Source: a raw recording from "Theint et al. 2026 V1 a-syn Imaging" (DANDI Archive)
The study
Lewy body dementias involve alpha-synuclein aggregates in cortical neurons and impaired visual perception. The authors inject primary visual cortex (V1) of Thy1-jRGECO1a mice with alpha-synuclein pre-formed fibrils, which seed aggregates, or a control solution, and image the awake mice through a cranial window over the following months.

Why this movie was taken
It is one of many recordings made to measure spontaneous and visually evoked activity. Mouse 408, awake and head-fixed, 4 months after injection; fibril or control is not stated. Two-photon imaging of upper-layer V1, depth not given. jRGECO1a brightens in neurons and their processes when they fire; it does not report aggregates. Left: fluorescence. Right: rise above each pixel's 30th percentile in this clip, black 0% to white +62%, smoothed; faint flickering grain is photon noise. By protocol, gratings in one of 8 directions were shown to the opposite eye for 1 s, then 3 s of gray screen; onsets and directions are not in the file. The clip is an excerpt of 150 frames over 59.6 s, 0.4 s apart, each averaging 4 raw frames (10 per second), so fast events are blurred. Pixels 1.1 µm. Aligned in-plane; motion in depth and bleaching uncorrected. The view may be rotated or mirrored.

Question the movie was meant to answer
Which neurons and processes in this field change in brightness while the mouse views gratings, when, and how strongly?

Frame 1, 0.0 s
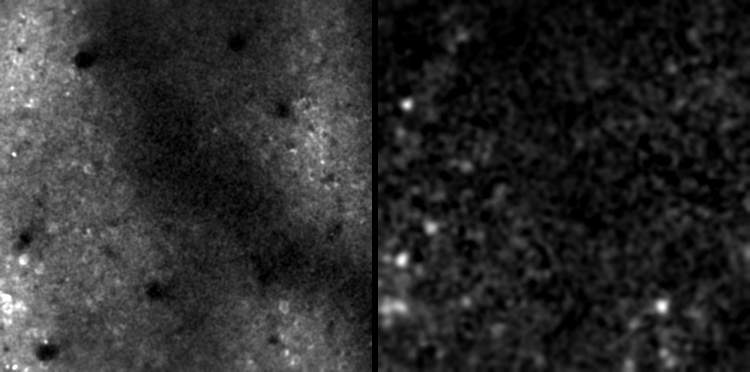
This is the upper-layer circuit of V1 in an awake mouse: excitatory neurons, which the Thy1 promoter mainly labels, embedded in a dense neuropil of dendrites and axons. When a neuron spikes, calcium enters through voltage-gated channels, binds jRGECO1a and brightens it; in V1 of anesthetized Thy1-jRGECO1a mice the signal then halves in roughly 0.1–0.2 s (PMC6181368), so most of a brief burst can clear within one or two of these 0.4 s frames. In healthy mouse V1, many of these cells prefer particular grating directions, so each stimulus should recruit a different sparse subset, on top of spontaneous and arousal-driven firing. The recording asks which cells do so here, four months after an injection of unstated type; it cannot show aggregates.

Small bright rings, best seen at the two sides of the field, are probably somata with indicator kept out of the nucleus, while the diffuse glow between them is neuropil. The dark round gaps are probably vessels cut in cross-section, and the broad diagonal dark band is probably the shadow of a surface vessel, where activity will be harder to detect.

At this moment the network is mostly quiet. A handful of soma-sized or smaller sites are above their own baseline, several near one edge of the field and one bright site on the opposite side, while the neuropil is only about 5% above its low baseline. Whether a grating is on is unknown, so these could be evoked or spontaneous.

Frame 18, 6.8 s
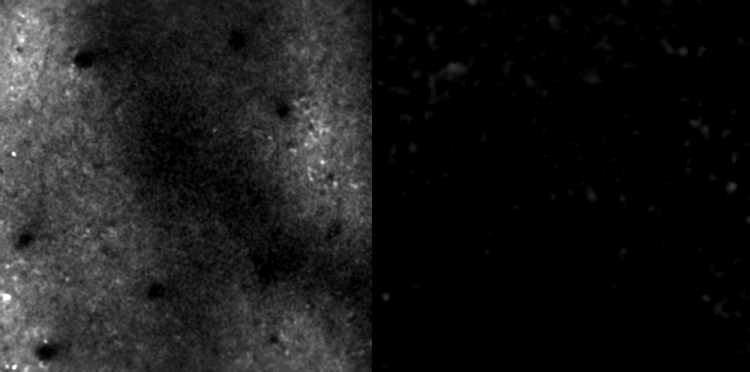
Small sets of neurons fire in turn, and twice the whole circuit brightens with them. The cell beside the vessel near the field's edge, already raised at 0.0 s, stays high until 1.6 s and fades through 2.4 s, as expected when spiking stops and calcium is cleared. At 2.0 s the neuropil rises nearly everywhere, by about 11%. Another cell at the same edge reaches the top of the scale by 2.4 s, with several others on that side, and the neuropil is back near baseline at 2.8 s. A second lift of about 8% follows at 6.0 s, and at 6.4 s a neuron just beyond the ring-shaped cluster, on the opposite side, fires strongly. Two lifts 4.0 s apart match the stimulus cycle, so a visual response is plausible, but two events are few.

At 6.8 s almost the whole field, including the vessel shadow, falls about 7% below baseline. The fine outlines of somata and vessels are preserved, which argues against a shift in depth. Ongoing neuropil activity may drop after the lift, or more blood may absorb light, as gratings cause in V1 neurons filled with calcium-insensitive GFP (PMC12119086). Such a small fall should not be read as neural silencing.

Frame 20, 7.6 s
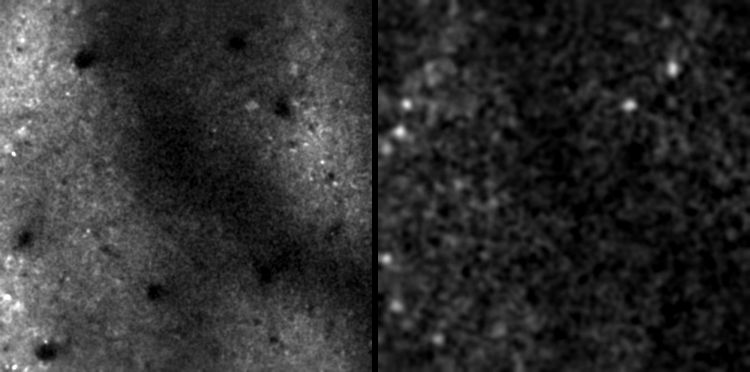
A sparse set of neurons fires as the neuropil signal returns. The field is still about 5% below baseline at 7.2 s and about 7% above it at 7.6 s, so this synchronous swing takes no more than one 0.4 s step. The fine pattern of rings and vessels looks the same before and after, so the change is more likely one of shared calcium, or of light absorption by blood, than of depth.

The local peaks at 7.6 s far exceed this general recovery. Two soma-sized sites on the side of the ring-shaped cluster, one toward the vessel there and one farther off, rise by about 45%. Several sites along the opposite edge do the same, including one that was already active at 0.0 s. The neuropil between them shows only a faint, grainy rise, so the spiking is scattered rather than network-wide. These cells fire between the widespread lifts rather than within them, so they may be firing spontaneously, with arousal, or late after a stimulus.

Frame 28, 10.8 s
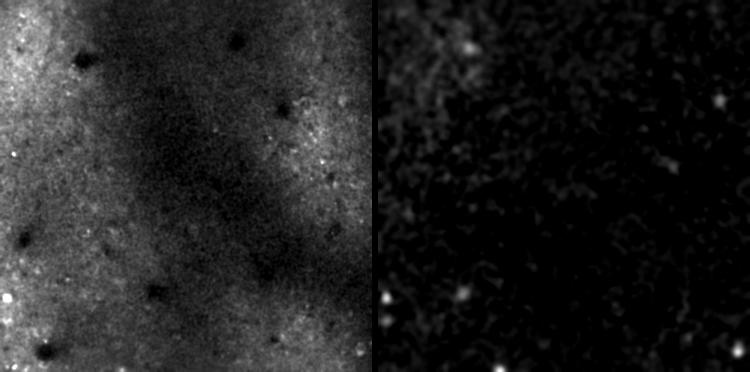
Individual V1 neurons keep firing in brief, separate bursts, now over a slower rise of the neuropil. One edge cell, raised at 7.6 s, is near baseline at 8.0 s, at the top of the scale at 8.8 s and half as bright at 9.2 s, which fits a second, stronger burst followed by calcium clearance. The cell toward the vessel on the cluster side stays raised at 8.0 s, fades by 8.8 s and rises again at 9.2 s, so it too probably fires twice. The neuropil climbs to about 9% above baseline at 9.2–9.6 s and is still raised at 10.4 s. This lift is broader in time than the two before it, so it spans 10.0 s, one stimulus cycle after 6.0 s, but need not be evoked alone.

At 10.8 s the neuropil drops back to baseline, and about half of the field is slightly below it. Several cells stand out against this fall, including one cut by the field's border and one at the far edge that was already bright at 10.4 s. Rising or holding while the neuropil falls fits their own spiking.

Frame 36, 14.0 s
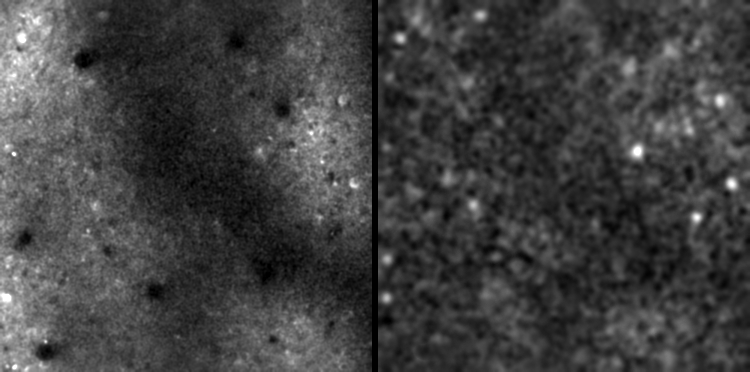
The circuit now shows its broadest rise so far, probably a visual response. The neuropil climbs by about 14% in one step at 14.0 s, and several neurons on the cluster side brighten with it. Three were modestly raised at 13.6 s, and two of them climb strongly, while another, at the margin of the vessel shadow, goes from faint to the top of the scale, as spiking would. Neuropil in mouse V1 responds strongly and more reliably than somata to gratings (PMC5519560), and this lift comes on the same 4 s beat as those at 2.0, 6.0 and about 10 s. Stimulus-linked arousal could contribute, and the onset itself is not recorded.

Before this, the neuropil stays 2–3% below baseline until 12.0 s while single cells fire. A pair of ring-shaped somata across the shadow brightens at 12.4 s and fades by 13.6 s. A far-edge cell fires more strongly, reaching the top of the scale at 12.8–13.2 s and gone by 13.6 s. These bursts precede the lift, so the later group is a new recruitment.

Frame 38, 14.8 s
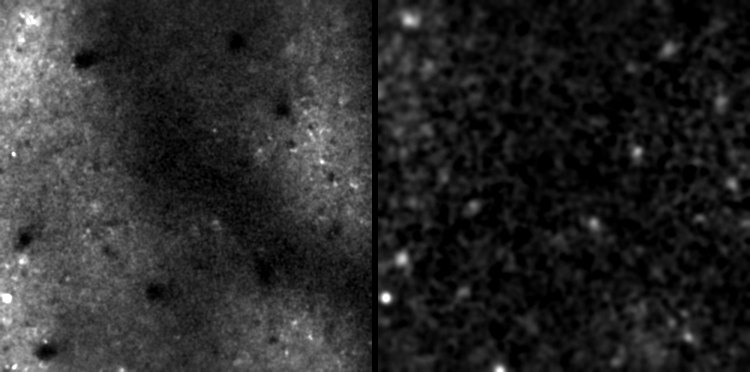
The broad recruitment breaks up within about 0.8 s, as individual neurons peak and fade at different times. The neuropil lift is already shrinking at 14.4 s, yet the neuron just beyond the cluster keeps climbing to the top of the scale while its neighbours fade. Across the shadow, a cell well inside the field climbs further to its peak at 14.4 s and is faint by 14.8 s, and a corner cell also peaks at 14.4 s. These opposing local changes are what separate spike bursts predict, each followed by calcium clearance.

By 14.8 s the group has dimmed, including the cell at the shadow margin, although a residual signal remains. A cell at the far edge stays near the top of the scale, so it probably fires longer, and two others, one cut by the field's border and one near the edge, have just brightened. The neuropil has fallen from about 11% to 4–5%, still slightly above baseline. Firing thus outlasts the shared rise in a few cells, which could reflect slower responses to a grating or spontaneous bursts.

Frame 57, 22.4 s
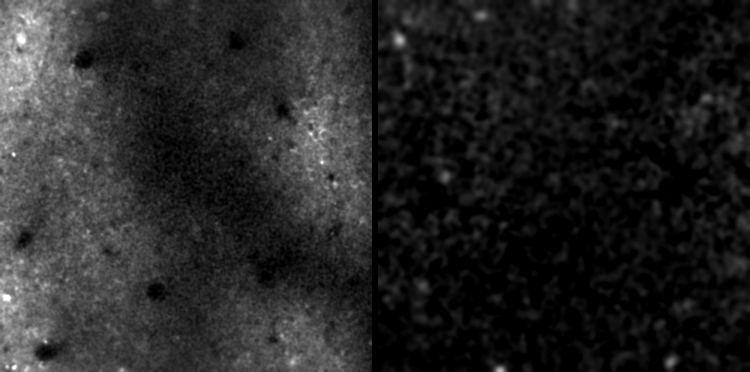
Firing in V1 returns to a sparse, shifting set of neurons, and some cells fire more than once. At 15.2 s two cells near the far edge are at the top of the scale; one of them fires again at 16.4 s, and a soma farther in follows at 16.8 s. A lift of about 6% comes at 18.0 s with a strong burst in a corner cell. At 18.4 s the neuron just beyond the cluster fires, as it did at 6.4 and 14.4 s, each time at multiples of 4 s. This repetition fits a cell driven by some of the gratings.

From 18.8 to 19.6 s the neuropil lies 5–7% below baseline over nearly the whole field, while rings and vessels keep their outlines. It recovers to about 7% above baseline at 20.4 s, when a ring-shaped cluster soma is raised, so not every rise follows the 4 s beat. Another neuron flares across the shadow at 21.2 s and is gone by 22.4 s. A weak lift at 22.0 s, again on the beat, brings up two cells near a corner.

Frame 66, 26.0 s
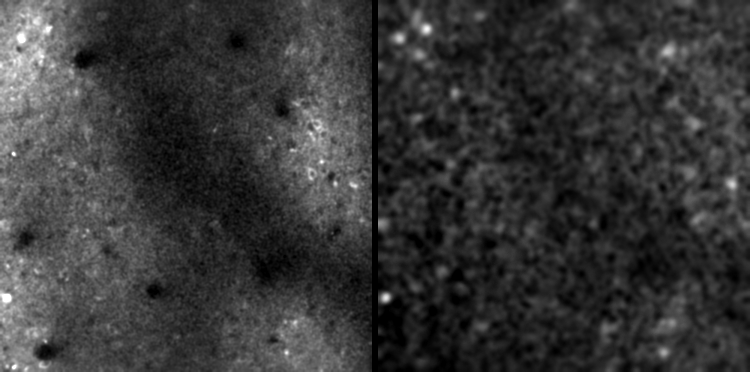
A soma in the cluster fires one strong, brief burst just before a widespread lift. It is near baseline at 24.8 s, close to the top of the scale at 25.2 s, at its peak at 25.6 s and only half as bright by 26.0 s. Such a fall fits calcium clearance, since jRGECO1a halves in 0.1–0.2 s in these mice under anesthesia (PMC6181368). Two nearby cells in the cluster rise less and fade sooner, while the neuron just beyond it climbs, so the neighbours fire separately.

Before this, scattered cells flare in turn: three near the borders at 22.8 s, and an edge cell at 24.0–24.4 s. The neuropil dips about 3% below baseline at 23.6 s in between.

At 26.0 s the neuropil lifts by about 10% almost everywhere as a pair of cells near a corner brightens. Shared synaptic drive could do this. Lifts have now come at 2.0, 6.0, about 10, 14.0, 18.0, 22.0 and 26.0 s, large or small on the same 4 s beat, so a response to the gratings is the likeliest explanation.

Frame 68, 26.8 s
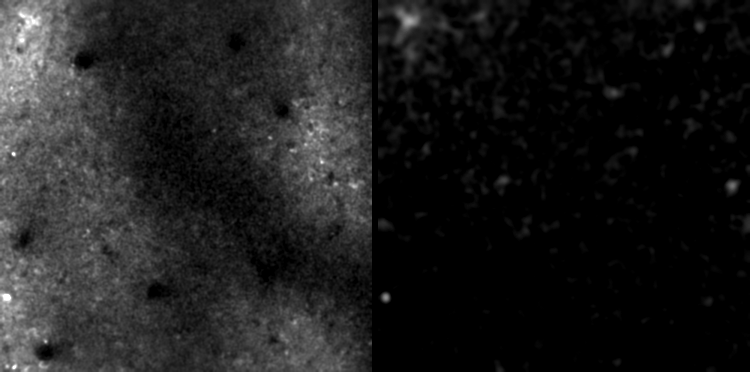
The neuron just beyond the ring-shaped cluster fires another strong burst as the widespread rise wanes. It is raised at 26.0 s and reaches the top of the scale at 26.4 s, when a soma at the shadow margin and one in the cluster also brighten. It did the same at 14.4 s, in the same part of the 4 s rhythm, so a repeated visual drive is likely. A far-edge cell and two corner cells peak at the same time, while the surrounding neuropil is already slightly lower. Their spiking therefore continues into the end of the shared rise.

By 26.8 s the neuropil has fallen to about 3–4% below baseline, and most bursting cells have lost most of their signal. With an indicator that halves in under 0.2 s, clearance alone can explain cells fading within one frame. The cluster's rings keep their pattern, dimmer but in place, so the fall does not require movement in depth. It probably reflects the end of the shared drive, perhaps with inhibition or blood absorption pushing the signal under its baseline.

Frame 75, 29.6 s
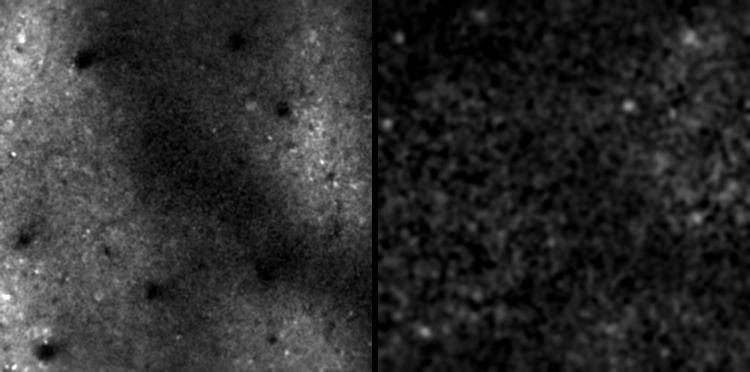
Individual neurons fire in overlapping bursts between the widespread lifts, with little population-wide change. The neuropil is back to about 4% above baseline by 27.2 s and stays near there. One soma above the ring-shaped cluster is raised at 27.2 s, at the top of the scale at 27.6 s and still bright at 28.0 s. It is near baseline at 28.4 and 28.8 s and bright again at 29.2 s, so it probably fires twice.

In the cluster, a ring-shaped soma climbs from modest at 28.0 s to the top of the scale at 28.4 s, stays bright at 28.8 s and is fading at 29.2 s. A cell at the field's border peaks with it, while a neuron beyond the cluster and another across the field flare only at 28.8 s. The distant cell is gone by 29.2 s, whereas the other two keep a residual signal, so they decline unequally, as separate spike bursts would.

If the lifts mark the gratings, these bursts fall mostly in the gray-screen period and are probably spontaneous or late activity. By 29.6 s the neuropil begins a weak new rise.

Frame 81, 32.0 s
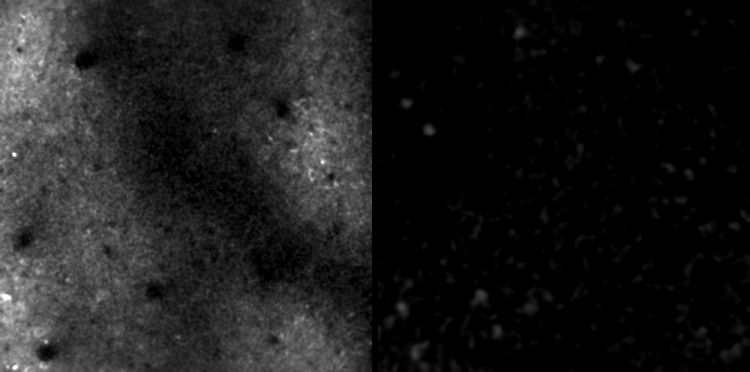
The neuron just beyond the ring-shaped cluster fires the strongest burst of this interval, again on the 4 s beat. It is indistinct at 29.6 s and at the top of the scale at 30.0 and 30.4 s, as it was around 14.4 and 26.4 s, while the neuropil rises only weakly, to about 5%. A cell can therefore respond strongly when the shared signal is small, as expected if it prefers that stimulus. Two somata toward the vessel shadow rise weakly with it, and a far-edge cell joins at 30.4 s.

By 30.8 s the neuropil drops about 3% below baseline, and the burst neuron keeps only a residual signal, lost by 31.2 s. Calcium clearance explains its decay, since the fine structure of the tissue is unchanged.

Other cells follow at 31.2 s, including one near the opposite edge and two near corners. One corner cell stays raised at 31.6 s and is gone by 32.0 s, when the neuropil dips again, to about 5% below baseline. These later bursts come after the lift and involve different neurons, so the active set has changed within about a second.

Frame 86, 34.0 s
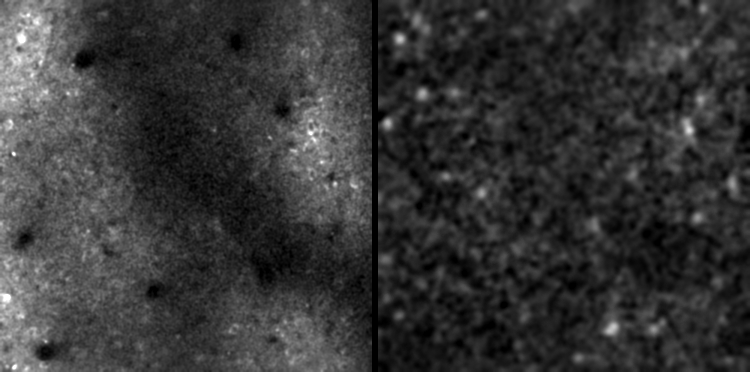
A few neurons in and around the ring-shaped cluster fire weakly before the signal lifts across the field. While most of the tissue is still below baseline, a soma low in the cluster is raised to about 30% at 32.4 and 32.8 s and is lost by 33.2 s. Across the shadow, a ring-shaped soma fires more strongly, reaching about 50% at 32.8 s, declining at 33.2 s and near baseline at 33.6 s. These staggered changes fit separate small bursts rather than one shared event.

At 34.0 s the neuropil lifts by about 10% nearly everywhere, including the shadow. Scattered cells brighten with it on both sides: two in the cluster, one in a corner, one at the far edge and one low in the field that had also risen at 2.0 s. This is a population response, not a relay between cells. Lifts of varying size have recurred on the same 4 s beat since 2.0 s, so gratings probably drive it, with arousal a possible contributor. The varying size could reflect direction or brain state; the movie cannot tell which.

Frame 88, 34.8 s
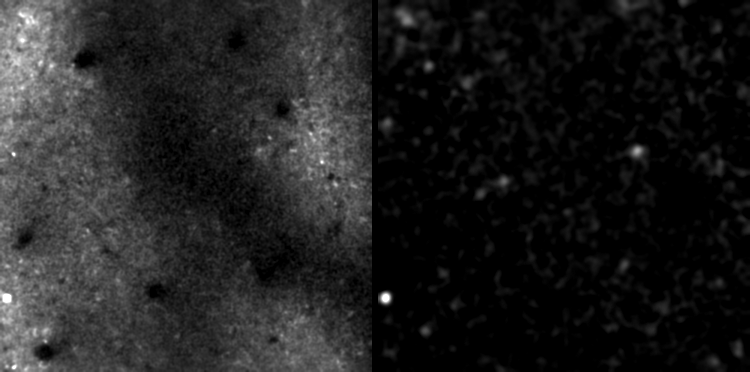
A neuron at the far edge fires a strong burst as the widespread rise collapses. This cell is not raised at 34.0 s, is clearly bright at 34.4 s, and nears the top of the scale at 34.8 s, when the surrounding neuropil is falling below baseline. It also peaked just after the lifts at 2.0, 14.0 and 26.0 s, so it probably responds late to some gratings.

Other cells peak earlier. A corner neuron raised at 34.0 s reaches the top of the scale at 34.4 s and is nearly lost by 34.8 s, and a close neighbour and a cell at the field's border flare at 34.4 s. Two sites low on the cluster side are already gone by then, while a soma at the shadow margin stays raised through the fall. These unequal timings show that the response is built from neurons with different latencies and durations.

The neuropil drops from about 9% above to 1–2% below baseline in one step. The cluster's fine pattern survives this, so the collapse fits the end of the shared drive, with rapid indicator clearance, better than a change in depth.

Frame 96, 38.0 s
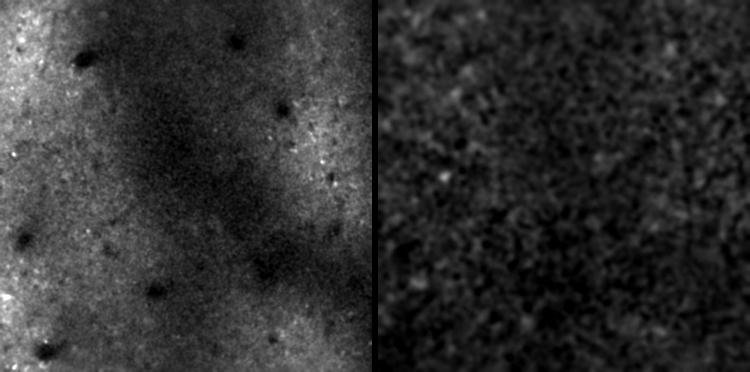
A second neuron at the far edge takes over, firing for about two seconds. The cell that was bright at 34.8 s keeps only a residual signal at 35.2 s, when the neuropil reaches its lowest level so far, about 9% below baseline. By 36.0 s a different soma, roughly 25 µm away along the same edge, is at the top of the scale. It stays there at 36.4 s, then holds at a lower level until 37.6 s and is gone by 38.0 s, which fits prolonged or repeated spiking. Neighbours can thus be active in opposite parts of the cycle: the first fires with the lift, the second in the interval after it.

A local group joins in. A ring-shaped soma farther into the field flares at 36.4 s and weakens at 36.8 s, when a neuron lower down is bright; another close by peaks at 37.2 s. These staggered peaks suggest separate bursts.

By 38.0 s only one small site stands out, over a diffuse neuropil lift of about 7%, again on the 4 s beat. The neuropil can therefore rise with few strongly active somata in view.

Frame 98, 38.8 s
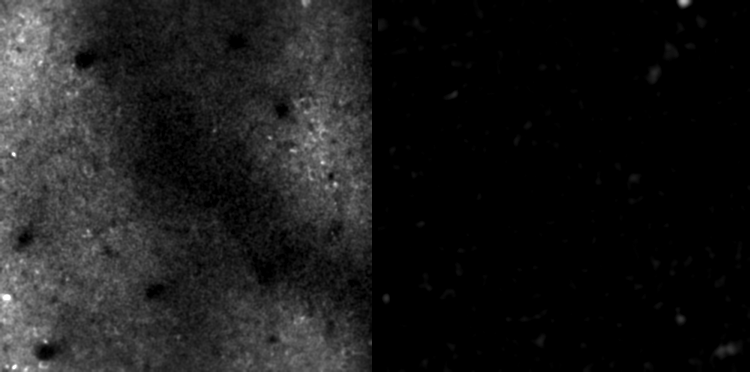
A few neurons keep firing as the shared rise ends. A neuron cut by the field's edge, on the side of the ring-shaped cluster, is not distinct at 38.0 s, is raised at 38.4 s and remains nearly as bright at 38.8 s, when almost everything else, including the vessel shadow, is below baseline. Holding its signal against this general fall favours its own spiking. The neuron just beyond the cluster, which fired strongly at 30.0–30.4 s, flares again only at 38.4 s and more weakly, in the same late part of the 4 s rhythm.

The diffuse lift of 38.0 s is already weaker at 38.4 s, mainly in the half of the field away from the cut cell. It then gives way to a level about 6% below baseline at 38.8 s. The somata and vessels keep their outlines as this happens, so the loss is probably a synchronous drop of neuropil signal after the response, with blood absorption a possible contributor. Two patches between the edge cell and the cluster stay faintly raised at 38.8 s, too weakly to call new firing.

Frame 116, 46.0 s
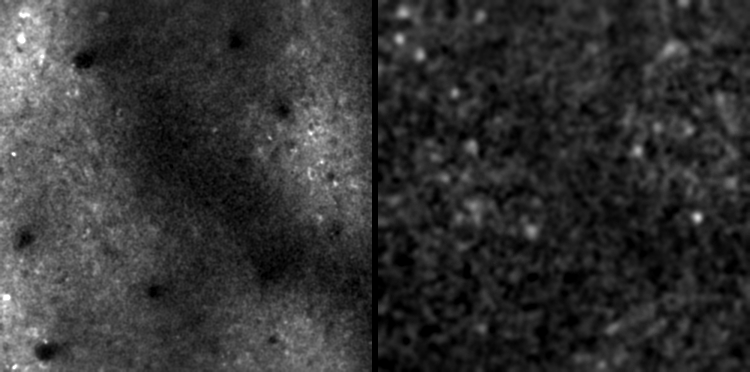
Single neurons in and around the ring-shaped cluster fire strong, isolated bursts between two more lifts. At 39.6 s a cluster soma and one across the shadow flare together. A soma beyond the cluster is raised at 40.8 s and reaches the top of the scale at 41.2 s, with a short extension that may be a dendrite, and is gone by 42.4 s. A weak lift of about 5% at 41.6 s brings up two cluster somata, and the neuropil is nearly 8% below baseline at 42.8 s. Another cell low in the field is raised at 43.2–43.6 s.

The clearest event is a cluster soma at 44.8–45.2 s: its rim brightens to the top of the scale around a dark nucleus while the neuropil is below baseline. It has weakened at 45.6 s, and by 46.0 s its ring is still outlined but near baseline, so calcium clearance explains the fall. A cell low on the cluster side also peaks at 45.2 s.

At 46.0 s the neuropil lifts by about 8% across the field, and several soma-sized sites brighten, some in the opposite corner. The 4 s beat makes a response to a grating likely.

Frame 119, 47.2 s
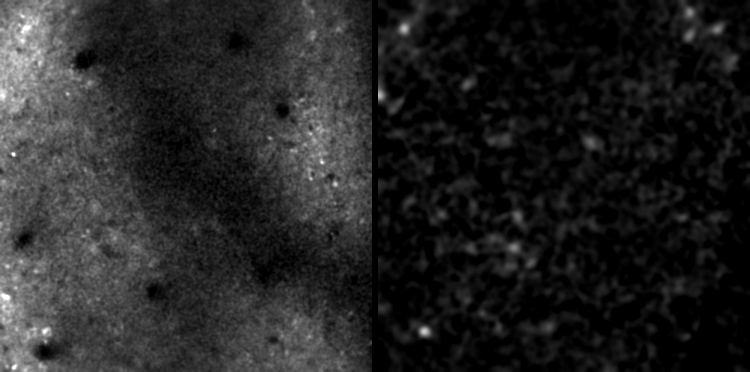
The widespread lift peaks as neurons on both sides of the field fire together, then declines over about 0.8 s. From 46.0 to 46.4 s a site at the shadow margin climbs to nearly 50%, a cell in the ring-shaped cluster and the neuron just beyond it rise, and a cell at the field's border appears. Across the shadow another cell flares, while a site beyond the cluster, bright at 46.0 s, only weakens slightly. These unequal changes over a neuropil about 8% above baseline fit spiking within a shared, probably visually driven episode.

By 46.8 s nearly all of these cells have faded, although the neuropil is still about 5% above baseline; it reaches about 1% at 47.2 s. With an indicator that halves in under 0.2 s, cells that stop firing together can fade within one frame. This lift is not followed by the usual drop below baseline.

One neuron beside the vessel in the lower corner away from the cluster is raised at 46.8 s and brighter at 47.2 s, while its surroundings dim, so it probably fires then. A few sites near the upper corners and edge also begin to rise at 47.2 s.

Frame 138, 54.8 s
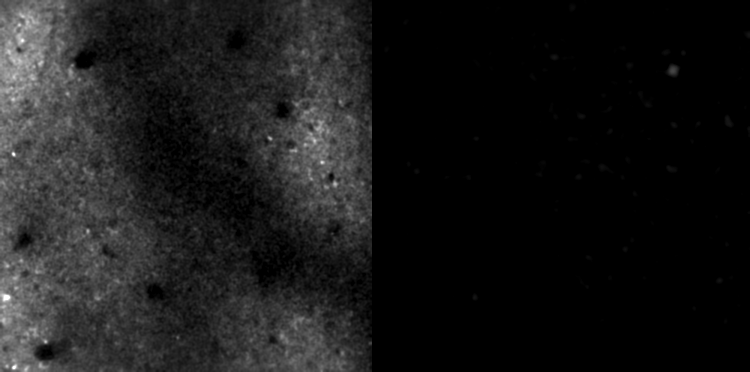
Firing in V1 stays sparse and passes from neuron to neuron, over two weak lifts. At 47.6 s a group of somata near the corner on the cluster side brightens together, with an edge cell opposite. A ring-shaped soma above the cluster flares at 48.4 s and is gone by 49.6 s, as a short burst would predict. A different neuron, low across the shadow, stays raised from 48.0 to 49.6 s, so it fires longer or repeatedly. At 50.0 s the neuropil rises by about 6%, with weak activity in the neuron just beyond the cluster, and falls 6–8% below baseline at 50.8–51.2 s.

A border cell is bright at 52.0 s, and a soma across the shadow flares at 52.4 s with a weaker one on the cluster side; the latter two are near baseline by 53.6 s. At 54.0 s a corner neuron and a far-edge neuron fire strongly while the neuropil gains only about 2%, so single cells can respond on the 4 s beat with little shared signal.

By 54.8 s almost the whole field is about 9% below baseline. The cluster's outlines persist, so this is probably shared dimming rather than movement or silencing.

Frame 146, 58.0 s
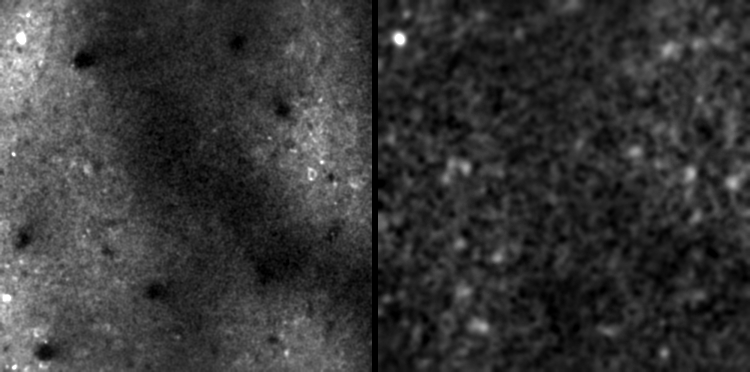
A ring-shaped soma in the cluster fires the strongest burst of this interval just before the signal lifts across V1. It is near baseline at 56.4 s, bright at 56.8 s, at the top of the scale at 57.2–57.6 s and only moderately raised by 58.0 s. Its rim stays outlined around the dark nucleus, so calcium clearance explains the fall. A second soma nearer the shadow peaks earlier, at 56.8 s, and two cells elsewhere peak at 57.2 s, so they fire separately. An edge cell across the field flares only at 56.4 s.

The neuropil is still about 9% below baseline at 55.2 s but has returned to baseline by 55.6 s, well before the next lift. At 58.0 s it jumps from 1–2% to about 10% nearly everywhere, including the shadow, and a neuron in the opposite corner goes from quiet to the top of the scale. The same corner neuron rose with the lifts at 2.0, 14.0, 26.0, 34.0 and 46.0 s, and at 54.0 s with the weakest of them. A cell so often timed to the 4 s beat is probably driven by the gratings.

